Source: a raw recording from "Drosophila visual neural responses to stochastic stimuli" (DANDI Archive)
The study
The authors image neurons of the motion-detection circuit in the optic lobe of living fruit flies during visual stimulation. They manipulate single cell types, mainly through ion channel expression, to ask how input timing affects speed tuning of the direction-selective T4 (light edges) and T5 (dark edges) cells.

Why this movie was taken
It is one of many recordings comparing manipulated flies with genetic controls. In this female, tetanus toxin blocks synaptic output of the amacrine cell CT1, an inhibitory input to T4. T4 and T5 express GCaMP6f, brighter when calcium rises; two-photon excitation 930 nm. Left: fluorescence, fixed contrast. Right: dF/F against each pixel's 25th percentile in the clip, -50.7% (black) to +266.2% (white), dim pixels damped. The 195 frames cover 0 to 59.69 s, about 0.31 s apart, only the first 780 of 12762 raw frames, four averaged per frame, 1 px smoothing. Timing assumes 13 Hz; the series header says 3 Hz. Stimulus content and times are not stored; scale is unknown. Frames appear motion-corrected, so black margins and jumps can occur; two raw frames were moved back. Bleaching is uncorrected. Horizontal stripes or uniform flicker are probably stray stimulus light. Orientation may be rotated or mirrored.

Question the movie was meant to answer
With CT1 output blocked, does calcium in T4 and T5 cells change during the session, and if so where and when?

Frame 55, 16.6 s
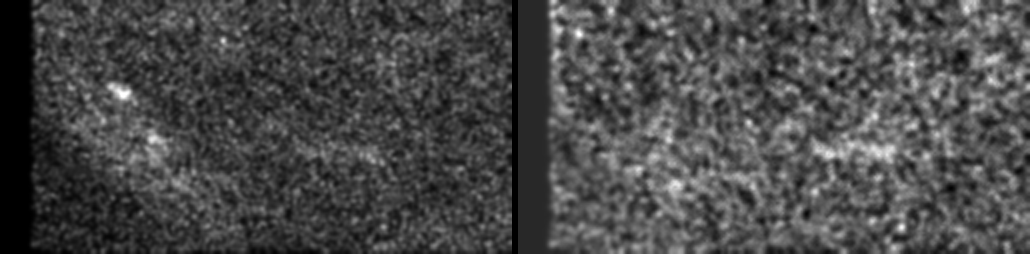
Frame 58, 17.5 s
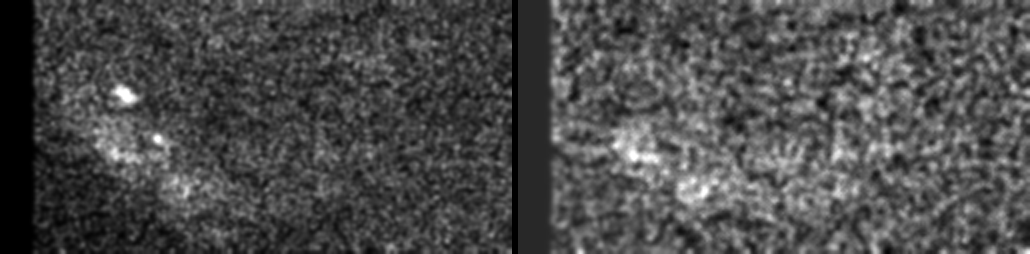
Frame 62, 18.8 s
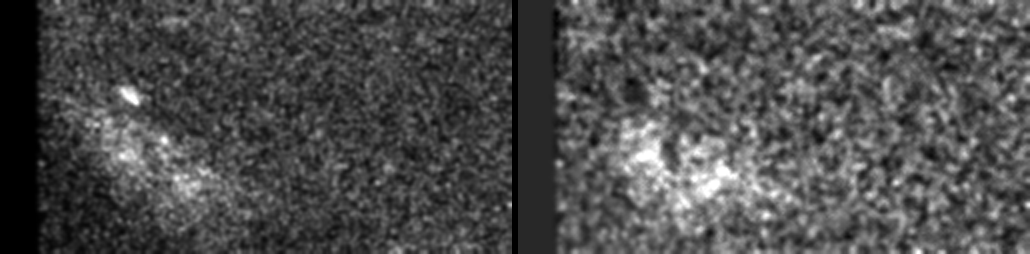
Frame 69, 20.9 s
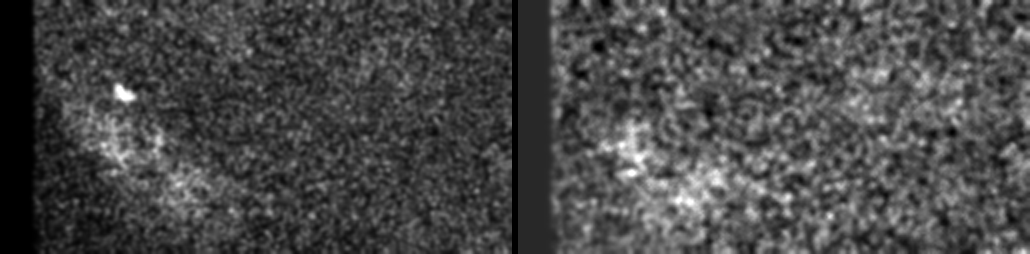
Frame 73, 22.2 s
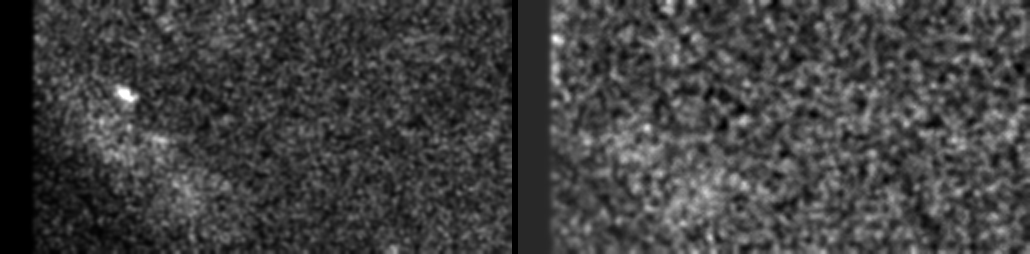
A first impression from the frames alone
One edge group keeps its calcium raised for about 16 s, through the dark phase, and drops to baseline just as light returns. Seen: both edge groups rise from about 16.6 s. The one nearer the edge is at rest by about 23 s. The deeper one declines to a low level at 25 s, climbs again to nearly half its earlier peak at 27.4-28.3 s, stays raised to about 32.6 s and is at baseline by 33.2 s, when the stray light begins its second rise. Established: GCaMP6f decay in neurons is much shorter than this, so indicator kinetics alone do not explain it; T5 is driven by darkening. Inference: a tonic depolarisation in darkness that light onset ends would be unusual for a motion detector, and missing CT1 inhibition could expose it. It did not recur in the second dark phase (about 50-58 s), so it depends on state, stimulus or focus.

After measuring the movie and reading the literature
One patch stays active in the dark, once
In one fly whose CT1 inhibitory cell was silenced, a patch of motion-sensing nerve fibres glowed a second time for about six seconds while stray light was at its lowest and went quiet within about a second of the light returning, but it did so in one of the two dark periods that could be judged, so chance and the effect of CT1 remain undecided.

What the claim needs could not be tested: many dark phases aligned to light over the whole recording. The one repeat available, the second dark phase, went against it.

T4 and T5 cells normally give short calcium responses to moving light or dark edges. The first reader saw one T4/T5 patch in a CT1-blocked fly stay bright for 16 s, through darkness, and switch off at light return.

The late brightness is real, in one patch and one of two judgeable dark phases. At 27-32.4 s it sits about 24 raw units above later rest, where comparable quiet windows rise by about 3. Comparing the two dark phases directly, 85.3 against 63.7 raw units at equal stray light, removes subtraction and baseline choice as causes. Reference structures argue against focus. The signal drops within about three frames around 32.9 s, some 0-1.5 s after light begins to rise.

It is not one held response. The large event occurs in full light and decays; a second rises at 27 s with a shifted map, one sub-patch having almost rested between. Averaging and a single optical plane mix fibres, so different fibres fit at least as well as one cell held depolarised.

A randomly placed event of this length would match a dark phase at both ends in 4-8% of draws, without counting the choice of patch. One event therefore cannot establish locking. This fly also lacks the transients that other flies show near 12, 24, 34 and 47 s of the shared light cycle, and its largest event is in steady light.

One other CT1-blocked fly has signals in both dark phases, but most decay before light returns (23 of 26 and 19 of 22 blocks), and two patches rise at light onset. Prolonged signals also occur in its light phase. The third CT1-blocked fly and two controls show none.

I favour a several-second OFF-type response (about 40%), barely ahead of spontaneous activity (about 38%). That darkness drives it, light ends it or CT1 loss exposes it is untested. Responses near light edges last longer in the three CT1-blocked flies than in three others, but the order breaks at dark edges and the comparison is post hoc.

The nearest opened paper, PMC13211874, shows that blocking C2 or C3 releases non-motion T4 responses; sustained dark drive to T5's input Tm9 is also known. The source paper could not be opened; its abstract mentions only a CT1 role in speed tuning.

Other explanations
1. Spontaneous or state-linked event that happens to end near light return, about 38%. For: this fly lacks the stimulus-locked transients seen in other flies near 12, 24, 34 and 47 s, edge activity stops after 33 s, and the biggest event is in steady light; chance match of both ends 4-8% for one event before selection. Against: that match is not common. Untested: no behaviour or state record.
2. Stimulus content not stored with the file, such as a local feature in 27-32 s, about 15%. For: different structures light up at different times (right group about 10-16 s, strip 16-17 and 32.3 s). Against: no common activity at 27-32 s in other flies; nothing in the second cycle. Untested without the stimulus log.
3. Movement or focus confined to this corner, about 4%. For: up to 2 display px of y movement near 29-31 s. Against: steady references, phase-mean shift <=0.4 px, and a 6 s level that ends in a step.
4. Stray-light subtraction, averaging, excerpt or display, about 3%. Raw patch is 85.3 at 27-31.5 s against 63.7 at 51-56 s at equal stray light, so no subtraction or dF/F baseline is needed. Four-frame averaging and 1 px smoothing cannot create a 6 s change, but they blur the onset and end by about 0.3 s and mix neighbouring fibres in a single optical plane, which can make two fibres look like one held response. The excerpt is 780 of 12762 frames, so it cannot show how often this happens.
5. GCaMP6f decay of the 19 s event: excluded as sole cause by the second rise and changed map.

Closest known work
Nearest opened: PMC13211874 (opened, passages). Blocking GABAergic C2 or C3 makes T4 respond strongly to full-field light onset, more slowly with C3 block; T5 light-offset responses unchanged. Same: loss of an inhibitory cell exposes non-motion T4/T5 responses. Differs: other cells, light onset not darkness. Left as new: only a possible multi-second dark response with CT1 blocked, which is not established here.
PMC8371135 (opened, passages): Tm9, T5's main input, has sustained responses to full-field OFF. Same: a sustained dark drive to T5 exists. Differs: measured in an input cell, no CT1 block in the passages read.
PMC6917495 (opened, passages): T5 recordings show fast depolarisation and persistent, spatially offset hyperpolarisation, with CT1 a possible inhibitory source. Differs: no CT1 block, no dark plateau in passages read.
PMC5435463, PMC8967382: search abstracts only, not opened. Meier and Borst 2019 on CT1: cited in PMC6917495, not found by search, not opened.

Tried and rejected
First dark-minus-light z-maps overcounted: black margins and drift gave false areas, and a control patch (126,221) was a region with less stray light, not activity (raw 109 dark, 158 light). Replaced by the block test with the known plateau as positive control; its exact counts vary with crop and background (rec_15982347: 24 and 21 in a check, 26 and 22). Row-by-row ramp timing showed no consistent order, against a rolling flicker beat. The bootstrap interval for the fall collapsed to one frame and is not an accuracy claim. Third light onset not hinge-fitted (script error). The stray-light threshold and midpoint estimates are unreliable in rec_15982347, where neural signal contaminates dim pixels. Full-recording test not possible.

